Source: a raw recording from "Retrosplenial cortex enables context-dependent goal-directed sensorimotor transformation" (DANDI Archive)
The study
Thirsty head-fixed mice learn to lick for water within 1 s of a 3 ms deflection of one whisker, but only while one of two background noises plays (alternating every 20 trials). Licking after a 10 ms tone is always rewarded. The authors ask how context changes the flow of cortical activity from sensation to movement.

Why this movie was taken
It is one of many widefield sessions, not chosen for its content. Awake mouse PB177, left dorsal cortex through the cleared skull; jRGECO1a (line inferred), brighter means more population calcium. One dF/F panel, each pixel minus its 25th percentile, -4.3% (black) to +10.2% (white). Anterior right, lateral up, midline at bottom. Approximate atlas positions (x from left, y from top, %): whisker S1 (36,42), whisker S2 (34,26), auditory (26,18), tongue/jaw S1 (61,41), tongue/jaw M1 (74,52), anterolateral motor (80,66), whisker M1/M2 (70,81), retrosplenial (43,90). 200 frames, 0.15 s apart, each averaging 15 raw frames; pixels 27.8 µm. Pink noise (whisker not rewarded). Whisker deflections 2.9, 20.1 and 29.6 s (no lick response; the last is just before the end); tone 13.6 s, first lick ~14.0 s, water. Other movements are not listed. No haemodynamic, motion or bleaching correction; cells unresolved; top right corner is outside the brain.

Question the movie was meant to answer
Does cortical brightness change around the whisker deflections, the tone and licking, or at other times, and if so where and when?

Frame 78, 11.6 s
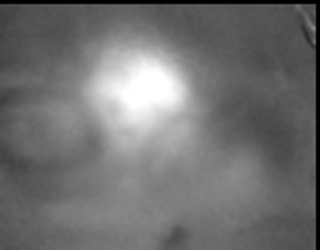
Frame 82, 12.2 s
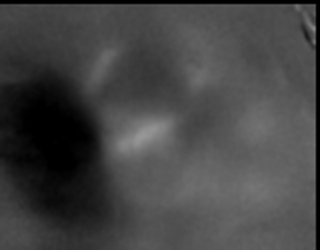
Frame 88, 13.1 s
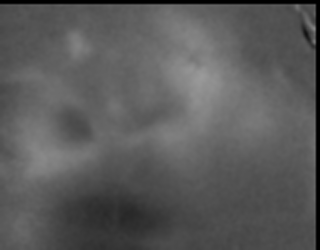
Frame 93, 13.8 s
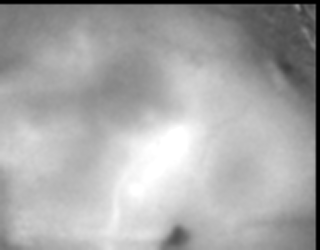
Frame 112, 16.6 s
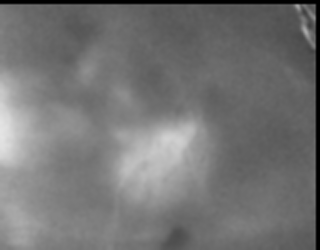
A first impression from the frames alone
Whisker-face S1 and a frontal disc, possibly its motor partner, are both left relatively low during the tone/lick brightening. At 13.8 s almost all cortex brightens, but two rounded zones stay dimmer: whisker/anterior barrel cortex and a frontal disc ringed by brighter tissue. Both are still discernible at 14.4 s. The notes mention only the S1 zone. The frontal disc lies close to the weak frontal focus seen with the giant face-cortex burst at 11.6-11.8 s, so the two sites that rose together there are spared together here. S1-M1 coupling is established. The inference is that a whisker/face sensorimotor loop is excluded from, or suppressed during, the switch to licking. There is only one tone trial, with probable brain movement.

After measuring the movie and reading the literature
Whisker touch-movement pair lags during cortical brightening
When a mouse heard a tone and licked, nearly the whole brain surface brightened, but the whisker touch area and a small frontal spot that normally varies with it brightened less than their surroundings; neither was switched off, and the same pattern appears in other bright moments with no recorded lick.

The test that matters most for the first reader's idea came out against it. If a whisker loop were shut out for licking, joint dips should belong to licking. They occur at 9 of 18 strong brightening peaks in five calcium movies, and only 2 of those 9 are at a listed lick onset. Tone hits versus misses, face video, and blood or motion correction could not be tested here.

What is seen: on one tone trial almost all dorsal cortex brightened while two territories lagged, whisker/face somatosensory cortex and a frontal disc between tongue/jaw and whisker motor cortex. The disc lies 0.7-1.2 dF/F points below its ring, at or above the 98th percentile of quiet frames. Its minimum stays within 12 px of one place in frames 92-96, then wanders by 20-25 px. Both zones still brightened by about 4-5 points, and the S1 dip began before the tone. This is relative under-recruitment, not silence.

The guess that the disc is S1's motor partner is supported. With the tone period removed, an S1 seed picks out a frontal island at the disc (r=0.56, none of 300 shifted nulls), and local-contrast correlation finds it in 5 of 5 calcium movies from 4 mice; a stricter pixel method finds it clearly in 3 of 5. It shifts laterally as the seed moves anterior, in 3 of 3 movies tested. The face-cortex burst has a frontal focus nearby.

Evidence against my reading: the tdTomato mouse also gives high correlations between the two sites (0.63-0.69), though as a broad vignette without an island or a disc at its two lick trials. In PB173 ordinary weaker gain explains the dim disc. The main-movie excess over gain is partly extrapolated, four quiet frames have an equal gap, and the ring is incomplete. Event minima miss the partner by about 20 px or more in PB176, PB177's second movie and, for the deepest point, PB190.

Baseline subtraction cannot make the dip; 15-frame averaging could hide faster responses; one excerpt gives one trial.

The nearest opened paper, PMC6859494, already shows whisker and tongue stimulation evoking paired S1 and frontal spots; PMC5196025 shows S1 defining and driving wM1. The source plots seed maps and early auditory series, but its figures were not available. What is left is a modest addition: the pair is sometimes low together, relative to its neighbours, in strong brightenings. Cause, direction and any role in licking are untested.

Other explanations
(1) Active lick-specific suppression of the whisker loop, about 0.05. For: main-movie residual below the quiet line, disc deepens with the tone. Against: both zones rise; 7 of 9 joint dips are not at a listed lick; S1 dip predates the tone. (2) Local contrast or lower static gain, about 0.18: the disc is just a saddle between a bright strip and a bright frontal crescent. For: incomplete ring, minima moving 20-25 px after frame 96, PB173 slope 0.74 and residuals about 0, large residuals extrapolated. Against: quiet slope 1.05 in the main movie, minima within 12 px of the independently mapped partner in 5 of 5 frames 92-96 (a random point within 8 px has a chance of 0.03, within 22 px 0.24). (3) Motion, vessels or blood, about 0.07. For: edge flicker, bright midline vessels, no correction; in tdTomato the S1-minus-ring and disc-minus-ring traces still correlate at 0.63-0.69, so that correlation alone is not specific. Against: the tdTomato pattern is a broad vignette, no island and no disc at 2 of 2 lick trials; joint dip at 0 of 2 peaks. One control mouse only.

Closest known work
Nearest: PMC6859494 (Mayrhofer 2019, passages opened): widefield C2 or tongue stimulation gives a primary spot and then a distinct frontal spot (wM1 1.3 mm lateral/1.5 mm anterior; tjM1 2.4/1.8), and silencing wS1 leaves auditory licking intact. Same: topographic S1-M1 pair, auditory licking. Different: evoked rises, not a joint relative low. PMC5196025 (Sreenivasan 2016, opened): wS1 axons define wM1 and wS1 inactivation inhibits wM1; whisking, not licking. PMC8285666 (Esmaeili 2021, opened): transient tjS1/tjM1 reduction after a whisker stimulus, then widespread activity largely tied to movement; the other body map is reduced. PMC13313688 (source, opened): seed maps and auditory series. Left as new: only the joint relative low of the pair during strong brightening, in 9 of 18 peaks, cause unknown.

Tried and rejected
Lick-specificity: 2 of 9 joint dips at a listed lick onset, so rejected as shown. Pixel correlation with global signal removed: no partner in PB173 and weak in PB177b; local contrast recovered both. Whisker-evoked check of the partner: S1 contrast rose clearly at only 2 of 9 deflections in 0.3 s windows, so the method does not see the known S1 response and says nothing about the disc. tdTomato correlation of the two contrast traces is 0.63-0.69, and the local-contrast correlation at the site is 0.64, so only the focal shape separates calcium from control. Static gain: disfavoured in the main movie by partly extrapolated residuals, not rejected in PB173. Event minima off the partner: PB176 tone by 23 px, PB177b by 19 px, PB190 f102-106 by 40 px for the deepest minimum (a weaker one lies at (222,176)), late main-movie frames by 20-25 px. PROCESSING: the per-pixel 25th-percentile subtraction is a constant offset and cancels in frame differences, so it cannot create the dip; 15-frame averaging merges tone, first lick and water and can hide an early rise or fall in either zone; filtering creates apparent minima between bright regions, so raw disc and ring values were also measured; the 30 s excerpt gives one tone trial and cannot establish reliability; lack of blood and motion correction could contribute. Pixel scale was not resolved, so no distances in mm are claimed.

